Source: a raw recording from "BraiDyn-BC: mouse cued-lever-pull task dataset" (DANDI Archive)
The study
The collection links wide-field calcium imaging of mouse dorsal cortex to behaviour over 15 sessions of learning to pull a lever for water after a tone. The same mice were also imaged at rest and, after training, under anaesthesia during sensory stimulation.

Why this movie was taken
It is one of the anaesthetised sensory sessions, not chosen for what it shows, so it may be uneventful. Head-fixed female mouse VG1-GC#52 (VGluT1-Cre::Ai162, 135 days old) has GCaMP6s in excitatory neurons, reporting population calcium, not single cells, through intact skull. Olfactory bulbs top, visual cortex bottom, left hemisphere left. Left panel: blue-excited fluorescence, fixed contrast. Right panel: blue dF/F minus violet-excited (calcium-insensitive) dF/F, against each pixel's 25th percentile in the clip; black -5.3%, white +14.1%. Some blood-flow signal may remain on vessels. Clip 0 to 59.4 s, 199 frames, each averaging 9 raw frames (about 0.3 s); no spatial scale. Flashing light to left eye: 3.8-4.8, 30.0-31.0, 53.9-54.9 s. Right-side stimulus (logged as whisker, type uncertain): 19.8-20.8, 41.7-42.7 s. No behavioural video. Motion-corrected by the authors; no bleaching correction stated.

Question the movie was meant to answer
Does cortical calcium activity change around the light and right-side stimuli, where and when, and how does it vary between stimuli?

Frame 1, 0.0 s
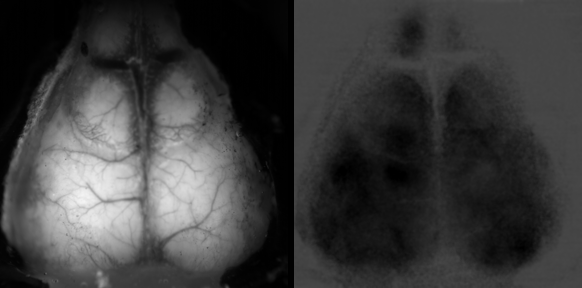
Excitatory neurons across both hemispheres of this anaesthetised mouse sit in a quiet moment, with population calcium below their own low-activity reference. GCaMP6s brightens when calcium enters firing neurons, and each pixel pools many cell bodies and much neuropil, so the signal follows areas rather than cells. The raw fluorescence shows the olfactory bulbs ahead of the two hemispheres, with haemoglobin in the midline sinus and branching surface vessels absorbing light.

In the corrected map most cortex is darker than the near-zero surround. The lowest patches lie in the left hemisphere, in central and lateral territory that is probably somatosensory, about 5% below reference; posterior right cortex is nearly as low, and the left olfactory bulb is also below reference, though less so. Under many anaesthetics, cortex alternates between silent and active states, so this could be a silent phase, but one frame cannot separate that from slow drift or imperfect blood-flow correction. The sinus and some vessels stay near zero, as expected where few neurons contribute.

The stimuli will test whether sensory input still reaches cortex. Because these pathways largely cross, left-eye light should favour right visual cortex, and a right whisker stimulus left barrel cortex. Neither has begun, so the left-right differences here are spontaneous or technical, not evoked.

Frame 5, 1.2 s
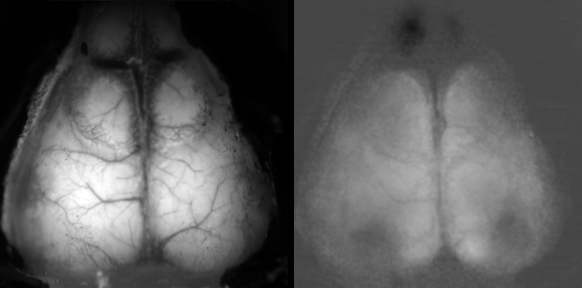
The cortex leaves its silent phase in a spontaneous wave of excitatory activity that sweeps from front to back through both hemispheres within about a second. Calcium rises first in frontal and anterolateral cortex by 0.3-0.6 s and reaches central and medial cortex by 0.9 s. At 1.2 s it is strong through central and medial territory, probably including limb and retrosplenial cortex, with a small peak in right posteromedial cortex, probably medial visual, while anterolateral cortex has already stopped rising. A posterolateral patch on each side, probably within visual cortex, lags behind but is filling in.

No stimulus has begun, so this is not evoked. The moving front and near-mirror symmetry fit an anaesthetic slow wave, a Down-to-Up transition in which recurrent excitation recruits neighbouring areas; most spontaneous slow waves in anaesthetised mice also travel from front to back [PMC9722264]. Callosal or shared subcortical drive probably keeps the hemispheres together. This supports the earlier silent-state reading and argues against slow drift. The left olfactory bulb stays low, so the wave largely spares it. Sensory responses must now be distinguished from such waves.

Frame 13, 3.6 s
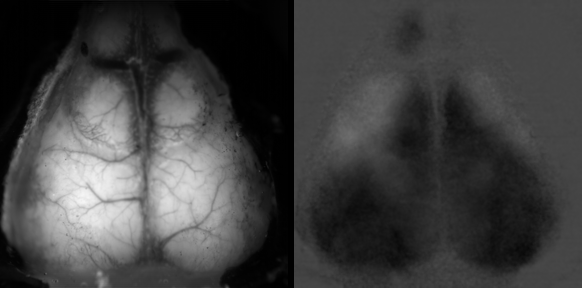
The excitatory network completes its Up state and drops back into silence, region by region. The wave peaks near 1.8 s over most of both hemispheres, as the lagging posterior patches fill in. Anterolateral cortex, recruited early, falls silent first, by about 2.1 s.

As the rest fades, paired foci in central cortex, probably limb somatosensory areas, stand out by 2.4 s and persist at 2.7 s. The left one is larger, with a tail reaching anterolaterally. Local recurrent or thalamic drive probably prolongs firing there, although slow GCaMP6s decay also stretches the signal. Anterolateral cortex reactivates on both sides from 2.7 s, more strongly on the left, and is weakening at 3.6 s, so different regions can enter active states separately.

Medial and posterior cortex now sit well below reference, consistent with a Down state, perhaps deepened by imperfectly corrected blood flow after the wave. No flash preceded these events, so the foci are spontaneous. The first light will reach a largely silent visual cortex.

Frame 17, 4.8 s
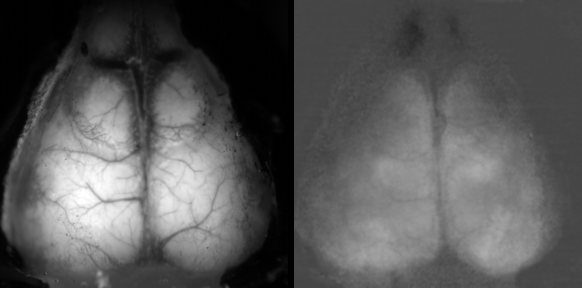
Excitatory cortex switches into another widespread Up state just after light reaches the left eye, and this one travels from back to front, opposite to the first spontaneous wave. Posteromedial cortex lifts slightly at 3.9 s. By 4.2 s both hemispheres are active around medial visual and retrosplenial territory, more on the right, while frontal and lateral cortex remains silent. Activity fills posterior and central cortex by 4.5 s, with right visual cortex ahead by about 1.3 percentage points, and reaches medial frontal cortex by 4.8 s, when the two sides are level.

The timing, posterior origin and brief right lead fit crossed thalamic input igniting visual cortex, with recurrent and callosal connections then spreading the Up state; in anaesthetised mice, flash-evoked slow waves do start in visual cortex [PMC9722264]. The raw surround does not brighten, which argues against light leaking into the camera. Still, the early medial rise is bilateral, and spontaneous waves can also run from visual to motor cortex [PMC5401891], so one trial cannot prove causation.

The paired central foci reappear, so these probable limb areas can join waves of either direction. The olfactory bulbs again do not join.

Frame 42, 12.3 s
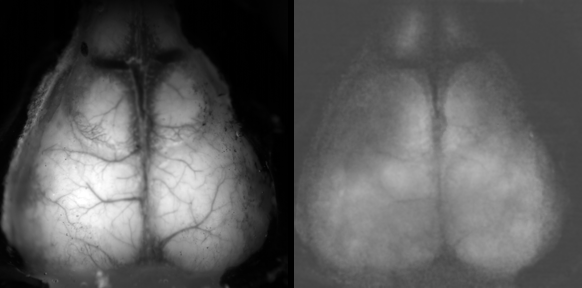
Excitatory neurons in visual cortex reach their strongest activity yet about 1.9 s after the flash began, then the network falls silent and reactivates without a stimulus. Sharply bounded posterolateral patches, probably visual cortex, brighten on both sides while the medial cortex between them weakens. The left patch leads from 5.1 s, and both approach the display ceiling at 5.7 s. Only as they decline, at 6.0-6.6 s, is the right patch larger. Crossed left-eye input alone would not predict that left lead, so this burst says little about side; recurrent or callosal amplification, an off-response or a coincident wave could produce it.

By 7.2 s a second surge is strongest in the probable limb foci. At 8.4 s almost only these foci remain, again outlasting the surrounding Up state.

Posterior and medial cortex are active again by 9.9 s, with left anterolateral cortex quiet behind a sharp border. It joins by 11.1 s, when only the left limb focus stands out, and is weaker again at 12.3 s, so local firing can be one-sided within a shared wave.

The olfactory bulbs, left more than right, climb steadily from about 10 s and rise above reference, through a cortical Up state as well as its decline. Their mitral and tufted cells probably follow a slower separate rhythm, though residual blood-flow signal could contribute.

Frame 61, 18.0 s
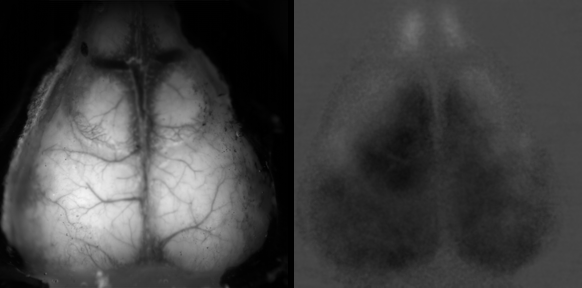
Without any stimulus, the excitatory network produces two strong Up states about two seconds apart, then falls silent. At 14.1 and 16.2 s posterior, central and medial frontal cortex fire together in both hemispheres while anterolateral cortex stays quiet. At 15.0 and 17.1 s anterolateral cortex is active as posteromedial cortex fades. The first of these anterolateral episodes falls between the two posterior peaks, closer to the second, so it could lead the next Up state as well as trail the last; a separate anterolateral rhythm is also possible.

The first Up state is strongest in right visual cortex, where a patch outlasts its surroundings at 15.0 s and leads the left by about two percentage points. The second peaks in the left limb focus and a more lateral left focus, perhaps barrel cortex. Since a modest right visual bias can occur without light, side alone is weak evidence for a light response.

By 18.0 s most cortex is below reference, deepest around the just-active left focus, suggesting post-activity silence, perhaps with residual blood-flow signal. Both olfactory bulbs remain raised, supporting their independence. The right-side stimulus is 1.8 s away.

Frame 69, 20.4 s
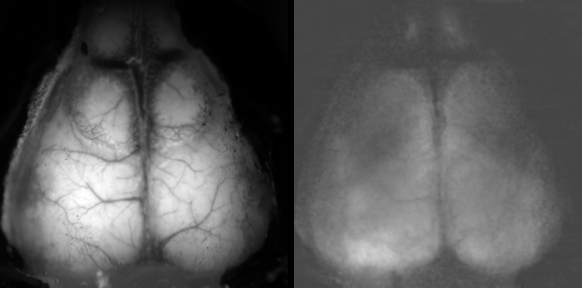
Excitatory cortex sinks into its deepest silence so far, then begins a new Up state just before the right-side stimulus, and left visual cortex pulls ahead just after it. At 18.9 s nearly all of both hemispheres is close to the display floor, with left central and frontal cortex on it. Recovery is slight at 19.2 s and clear at 19.5 s in posteromedial and anterolateral frontal cortex, so the stimulus at 19.8 s did not start it. The probable limb foci are still silent then, the left having been strongly active about three seconds earlier; synaptic depression or adaptation currents may delay them.

The two visual areas rise equally until 19.8 s. Then the left leads, slightly at 20.1 s and by 3.6 percentage points at 20.4 s, when left posterior cortex is the strongest site and central and anterolateral cortex is relatively weak. Left lateral cortex, where barrel cortex probably lies, gains much less, so this is not a clear whisker response. The onset and side would fit right-eye light if the stimulus is mislabelled, though one trial allows spontaneous asymmetry.

The olfactory bulbs decline through the silence and begin to recover as cortex reactivates, so they do not oppose it here.

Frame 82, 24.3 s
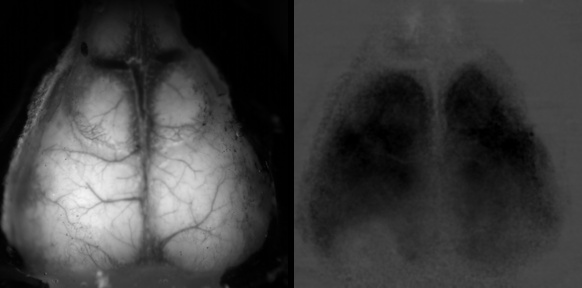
Left visual cortex stays active while the rest of the excitatory network falls silent, then reactivates, then falls silent again. Just after the right-side stimulus ends, at 21.0 s, most cortex drops toward or below reference but the left posterior patch persists. By 21.6 s it has a small focus at its anterior edge, while central cortex is deeply silent. The left visual lead that opened after stimulus onset holds at about 3.5 percentage points until 22.2 s.

A new bilateral Up state is present by 22.2 s. It peaks near 22.8 s in both visual areas, left first and larger, while anterolateral cortex is already quiet. Those patches outlast the rest at 23.7 s, and only a trace remains on the left at 24.3 s.

This persistence could reflect right-eye drive or local recurrent firing; the 41.7 s trial can test whether it repeats. A left lateral spot at 22.2 s might be barrel cortex, but appears too late for a direct whisker response, and the right side is equally active.

The olfactory bulbs stay raised through both cortical states and dim only as this Up state ends.

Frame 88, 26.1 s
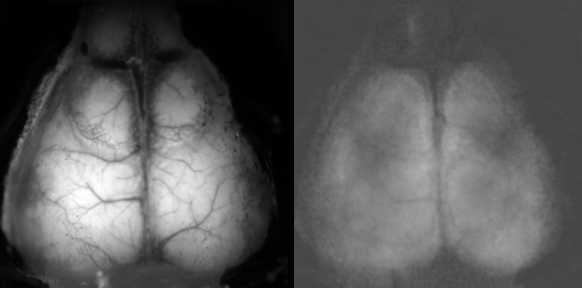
The excitatory network completes its Down state and launches another spontaneous Up state, more than three seconds after the right-side stimulus. The lingering left visual activity fades by 24.6 s while frontal and central cortex sinks further, deepest on the left at 24.6-24.9 s. Posteromedial cortex, probably retrosplenial and medial visual, then rises on both sides at 25.2 s as frontal-lateral cortex begins recovering. At 25.5 s posterior cortex is active and frontal-lateral cortex is back near reference, with an oblique silent band between them, which fills over the next 0.3-0.6 s.

Recruitment from two ends, as before the stimulus at 19.8 s, suggests preferred initiation sites rather than one travelling front. The band lies just in front of and lateral to the probable limb foci; it joins last and remains weakest at 26.1 s, while the foci themselves are already among the stronger sites. Adaptation or weaker excitatory drive in the band could explain this.

The wave does not grow from the left visual patch, so that persistent activity probably did not seed it. This unstimulated posteromedial start further weakens the case that light caused the 4.2 s wave.

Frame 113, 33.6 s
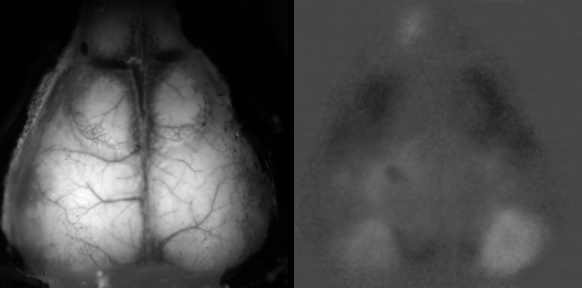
Right visual cortex fires within about half a second of the second left-eye flash while the rest of the excitatory network is shutting down, the clearest sign so far that light reaches cortex. Before the light, the network falls largely silent by 27.9 s and is active again by 28.5 s. At onset, 30.0 s, an Up state already fills frontal, probable limb and left lateral (perhaps barrel) cortex, so the light did not start it, and the two visual areas are equal. At 30.3 s right visual cortex begins to climb, and by 30.6 s it is the strongest site at about 9%, against 4% on the left, while limb and lateral cortex fall. Crossed thalamic input best explains a rise at this time, on this side, against the general decline.

By 31.2 s the other areas are silent and both visual patches have dipped but persist. They then fire again, far more strongly on the right: the patch reaches the display ceiling at 32.4-32.7 s, about 2.5 s after onset, and still leads at 33.6 s. This second burst probably reflects recurrent firing or rebound in a circuit the light had already engaged, joined by a modest Up state elsewhere. One such trial still allows coincidence, but spontaneous right bias so far has been about half as large.

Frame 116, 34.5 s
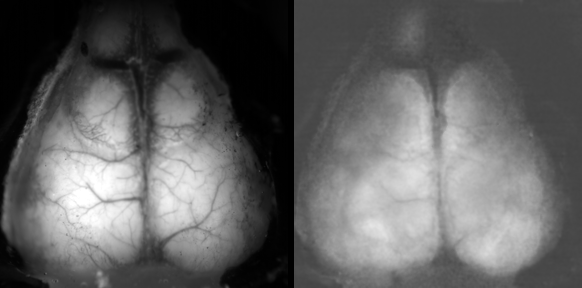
Excitatory cortex launches a new Up state about three seconds after the light, and this time posteromedial cortex is among the last areas to join. At 33.9 s calcium rises in medial frontal cortex on both sides and in central and left lateral cortex (perhaps barrel), while the area beside the posterior midline, probably retrosplenial, is still silent. It fills by 34.2 s, and most of both hemispheres is strongly active by 34.5 s, with anterolateral cortex weakest. The posteromedial start I called preferred is therefore not fixed.

The already active right visual patch barely changes as the wave begins, so it probably did not seed it; it brightens only as its surroundings do. By 34.5 s a focus in anterior left visual territory rivals it, so the right bias after the light is fading.

A small left central spot, probably within limb cortex, stays quiet at 33.9 s before joining, consistent with local adaptation. The left olfactory bulb remains raised throughout.

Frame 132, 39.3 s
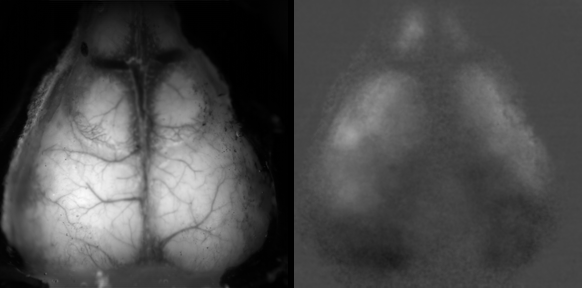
Excitatory cortex runs through two more spontaneous Up states, and the lead passes from visual to somatosensory territory. By 35.4 s anterolateral cortex is silent while both visual patches linger weakly. Central and medial cortex reactivates at 36.0 s. At 36.9 s anterolateral cortex and the left limb focus are strong but visual cortex is quiet; at 37.8 s posterior cortex has refired and anterolateral cortex has weakened, most clearly on the left. By 39.3 s only the anterolateral bands remain clearly active, with visual cortex below reference, deepest on the left. As at 14-17 s, anterolateral activity falls between posterior peaks, so it could lead the next Up state, trail the last or follow a separate rhythm.

The small spot quiet at 35.4 s lies inside the limb focus that reaches the display ceiling at 37.8 s and becomes its strongest part, so its pause is brief, as recovery from adaptation would predict. At 38.4 s lateral foci, perhaps barrel cortex, dominate on both sides, more broadly on the left. Left barrel activity at 41.7 s will therefore need tight timing to count as evoked.

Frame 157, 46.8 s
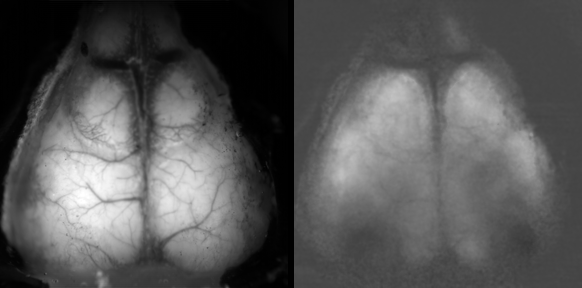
Left visual cortex again pulls ahead just after the right-side stimulus begins and outlasts the Up state, repeating the first trial. Most cortex is deeply silent at 40.5 s, anterolateral bands restart by 40.8 s, and both hemispheres are broadly active at stimulus onset, 41.7 s, so the stimulus did not start this wave. The visual areas are nearly equal at 41.4 s; by 42.3 s the left reaches 10%, twice the right, and the lead grows to about 6 percentage points at 42.6 s. By 43.2 s nearly everything is silent except the left visual patch and a weaker focus just ahead of it.

A left lateral focus, perhaps barrel or anterolateral visual cortex, is also strong at 42.0-42.3 s, but it was rising before onset and fades sooner than visual cortex. Two left visual leads at similar delays, against the right lead after the second left-eye flash, make crossed visual drive likely, so this stimulus may be right-eye light. Two trials still allow chance.

The next Up state is strongest in posterior cortex, left more than right, at 44.4 s. Frontal cortex leads by 45.6 s, and frontal-anterolateral bands dominate on both sides at 46.2-46.8 s while visual cortex passes through a silence and begins to recover. That late, bilateral activity is not a direct whisker response.

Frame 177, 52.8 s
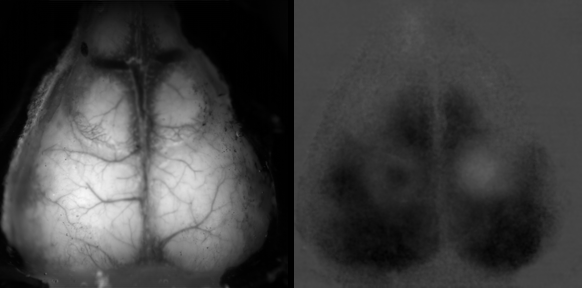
The excitatory network keeps cycling without a stimulus, passing activity from visual to limb territory before a deep Down state. By 47.7 s posterior and central cortex has refired while anterolateral cortex is quiet, and a similar pattern is present at 48.9 s, with the limb foci strongest between them at 48.6 s. After a silence at 49.8 s, deepest frontally and anterolaterally, posterior and central cortex reactivates by 50.7 s. By 51.9 s visual cortex is silent and the right limb focus dominates, outlasting nearly everything at 52.8 s.

A small right posteromedial focus is brighter than its left partner in these waves, as it was in the first spontaneous wave, but across visual cortex the right exceeds the left by only about one percentage point. That is far less than the five- to six-point leads after the 30.0 and 41.7 s stimuli, so this spontaneous bias hardly weakens the case for crossed visual drive.

The left limb focus now fires as a ring around a quiet core, the spot that paused earlier. Its recurrence suggests stronger local inhibition or adaptation there, though the same core was the strongest part of the focus near 37-38 s, so it may simply swing more widely. The last flash, 1.1 s away, may find visual cortex deeply silent, which would make a cleaner test.

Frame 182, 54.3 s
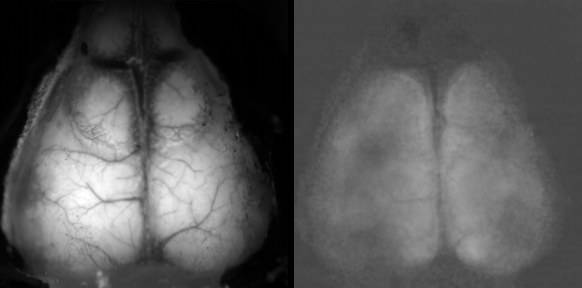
Excitatory cortex falls into another deep Down state, then starts a spontaneous Up state that overlaps the last left-eye flash. The right limb focus fades by 53.4 s. At 53.7 s frontal-anterolateral bands activate on both sides, around light onset at 53.9 s and while visual cortex is deeply silent, too far from visual territory for the light to have started this wave. Medial and central cortex joins by 54.0 s, leaving posterolateral visual patches silent on both sides.

A small right posteromedial focus, probably medial visual cortex, is faint at 54.0 s and the strongest site by 54.3 s, brighter than its left partner. This is tempting as a light response, but the same focus led by a similar margin in unstimulated waves at 1.2-1.5, 47.4 and 50.7 s, so it is probably a routine feature of how waves enter posterior cortex here. The wider right visual area leads the left by only about one percentage point at 54.3 s, in the direction expected for crossed input but much less than after the second flash.

The left limb core has largely joined by 54.3 s, leaving a weaker zone anterolateral to it.

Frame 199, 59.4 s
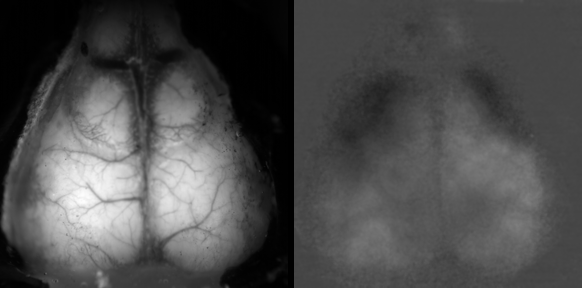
Visual cortex fires a sharply bounded burst after the last flash while central cortex goes silent. At 55.2 s the wave has faded to weak activity in anterolateral bands and right lateral and posterior cortex. Posterolateral visual patches then build on both sides to a peak near 56.1 s, larger and brighter on the right, at about 8% against 7%, while limb cortex drops below reference.

Visual peaks have now followed all three flashes, 1.9-2.7 s after onset, but the first was left-led, later visual surges also followed both right-side stimuli, and Up states recur at a similar interval. Delay alone is therefore weak evidence. Side is better: after the flashes the right visual area led by up to 5 percentage points at 30.3-33.0 s, by 1-2 here, and only briefly at 4.2-4.5 s, whereas the left led by 4-6 after both right-side stimuli. Crossed input probably biases visual cortex, with recurrent firing or rebound producing the later burst.

Visual activity wanes by 57.0 s as limb and anterolateral foci appear. A broad Up state then builds to 58.5 s, peaking in left posterior cortex, which leads the right by about 3 points at 58.2 s without a right-side stimulus, so moderate asymmetry can arise on its own. At 59.4 s anterolateral cortex is below reference while weak posterior activity remains. The right-side stimulus produced no clear barrel response.

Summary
Excitatory neurons in this anaesthetised cortex alternate between active Up states and silent Down states, with Up states peaking every 1.2-4.5 s (median 2.7 s). Recurrent excitation probably spreads each Up state, adaptation probably helps end it, and callosal or shared subcortical input probably keeps the hemispheres closely paired. GCaMP6s decay stretches the apparent activity.

Routes varied. The first spontaneous wave ran front to back (0.3-1.2 s), and the wave at 4.2-4.8 s ran back to front. Others rose from two ends (25.2-25.5 s) or joined posteromedial cortex late (33.9-34.5 s). Limb and visual areas often outlasted their surroundings. Deep silences came near 18.9, 24.8, 40.5 and 53.4 s.

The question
Partly, and mainly through side. Up states were starting or under way at four of five onsets (all but 3.8 s), so the stimuli mostly reshaped ongoing waves. The clearest light response followed the second flash: right visual cortex rose to 9% by 30.6 s, 0.6 s after onset, against 4% on the left and while other areas fell, then burst to 13% at 32.7 s. The right lead was small after the third flash (1-2 percentage points) and brief after the first (4.2-4.5 s), before the left took over.

After both right-side stimuli the left visual area pulled ahead within about 0.3-0.6 s, by up to 3.8 and 5.9 points, and outlasted the Up state. Left lateral cortex gained less or was already rising. In another mouse given confirmed right whisker-pad stimulation, left barrel territory instead exceeded visual cortex, and in a third mouse with the same uncertain log entry left visual cortex again led. Right-eye light is therefore more likely than whisker stimulation, but this recording cannot prove it.

Late visual bursts followed every flash by 1.9-2.7 s, but that matches the spontaneous interval. A right posteromedial focus at 54.3 s also occurs in unstimulated waves, and left bias of 3 points arose at 58.2 s, several seconds after the last flash. Five trials and 0.3 s sampling limit certainty about cause and latency.

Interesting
Anterolateral and posteromedial cortex can briefly be opposite: anterolateral bands are active over silent visual cortex at 39.3 s, and the reverse holds at 59.4 s. Over the whole clip, however, they rise and fall together weakly (correlation 0.3-0.45), with anterolateral cortex tending to lead by up to 0.3 s, so steady forward passage from posterior cortex is unlikely. Staggered recruitment or two coupled rhythms could explain this. I am confident of the pattern, not the cause. Silencing one zone could separate them.

The left limb focus has a core that pauses or joins late (33.9, 35.4, 51.9-54.3 s) yet is its strongest part near 37-38 s. Local inhibition, adaptation, simply wider swings, or vessel or correction effects could explain it. My confidence is moderate for recurrence, low for mechanism. Mapping limb responses, then two-photon imaging or electrodes there, would test it.

The olfactory bulbs, left more than right, start below reference, are raised at 12.3 and 39.3 s, and return near it by 59.4 s, without following each Up state. Slow bulb activity, breathing, blood flow or drift could contribute. I am sure of the slow change, unsure it is neural. Respiration recording, bulb electrodes and calcium-insensitive fluorophore controls would help.

